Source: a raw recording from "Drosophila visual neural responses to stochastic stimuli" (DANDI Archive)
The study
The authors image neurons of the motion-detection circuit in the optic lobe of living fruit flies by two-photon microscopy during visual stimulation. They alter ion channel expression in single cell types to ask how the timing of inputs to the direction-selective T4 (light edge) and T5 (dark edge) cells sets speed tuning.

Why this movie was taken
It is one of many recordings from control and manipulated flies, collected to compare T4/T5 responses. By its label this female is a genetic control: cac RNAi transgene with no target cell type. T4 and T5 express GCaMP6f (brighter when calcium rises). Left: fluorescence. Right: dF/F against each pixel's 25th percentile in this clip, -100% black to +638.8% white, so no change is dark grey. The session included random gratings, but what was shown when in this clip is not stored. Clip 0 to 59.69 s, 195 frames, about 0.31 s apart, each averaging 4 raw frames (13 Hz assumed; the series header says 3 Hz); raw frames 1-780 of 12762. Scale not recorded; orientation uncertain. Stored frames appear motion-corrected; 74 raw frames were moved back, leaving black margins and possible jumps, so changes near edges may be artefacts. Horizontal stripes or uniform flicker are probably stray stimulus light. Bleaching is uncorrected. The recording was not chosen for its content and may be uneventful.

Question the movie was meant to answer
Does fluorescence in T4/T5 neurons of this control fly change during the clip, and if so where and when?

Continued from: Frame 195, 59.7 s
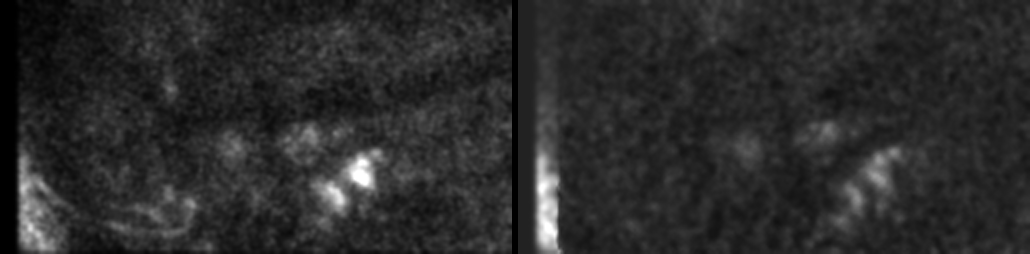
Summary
T4 and T5 neurons compute the direction of light- and dark-edge motion. From other work, each cell compares differently timed inputs from neighbouring points, and depolarisation opens calcium channels, which GCaMP6f reports; their terminals map the visual field. In this control fly two kinds of response alternate over mostly quiet neuropil. Small groups of processes hold calcium for seconds: a first lower group (8.3-13.2 s), a second group with the kinked process (16-20.6 s), a cluster and forked process (from about 21.5 s to 25.8 s), an oblique band (25.8-31 s), the kinked process again as part of a string, with an upper patch (34.5-39 s), a lower stretch (47-50 s), a forked process (50.8-56 s) and two lobes (from 56.9 s). Between them, activity travels across the tissue in one to two seconds, four times: inward past the looped fibres at 11.7-12.9 and 23.7-24.9 s, and in the opposite order, outward from the upper neuropil, at 33.2-35.4 and 45.8-47.4 s. Jumps of the registered field near 14, 22, 26 and 46 s leave some tissue unsampled.

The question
Yes, fluorescence changes, at many sites and repeatedly, and most of it is very probably calcium. The looped fibres stay in place to within a few per cent of the distance the travelling responses cover, so movement or refocusing can't produce those runs, including the 33.8 s flare and the 45.8-46.2 s string and arc. The strongest local evidence comes from sites that respond twice: the first group and the final lobes, and the kinked process with its string. The 0.0 s bands, the fine lines at 13.8 s and the bright edge strips remain weak evidence. No stimulus is stored, so no change can be assigned to a direction or cell type. But three other control flies show activity rising and falling at the same clip times (time courses correlate near 0.8, against at most 0.67 when shifted), so the activity is probably driven by a common visual protocol.

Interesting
First, activity travels across neighbouring processes, twice in each order, and runs the same way at the same times in two other control flies. An edge moving in opposite directions across a retinotopic map would explain it. Confidence is high for the travel and moderate for the cause; aligning the stimulus log, and mapping receptive fields at each site, would test it.

Second, whole patterns recur: the 9-11 s pattern returns about 48 s later, here and in two other controls, and the kinked-process pattern of 18.8 s returns at 38.8 s. A repeating stimulus sequence is the likely reason. The rest of the session would show whether the cycle continues.

Third, neighbours can run in opposition, as when the second group falls by more than half while the kinked process climbs to its peak (17.2-18.8 s). Different receptive fields or preferred directions could do this, or T4 beside T5; confidence in the staggering is high, in its cause low. Labelling T4 and T5 separately, with single light and dark edges, would separate them.

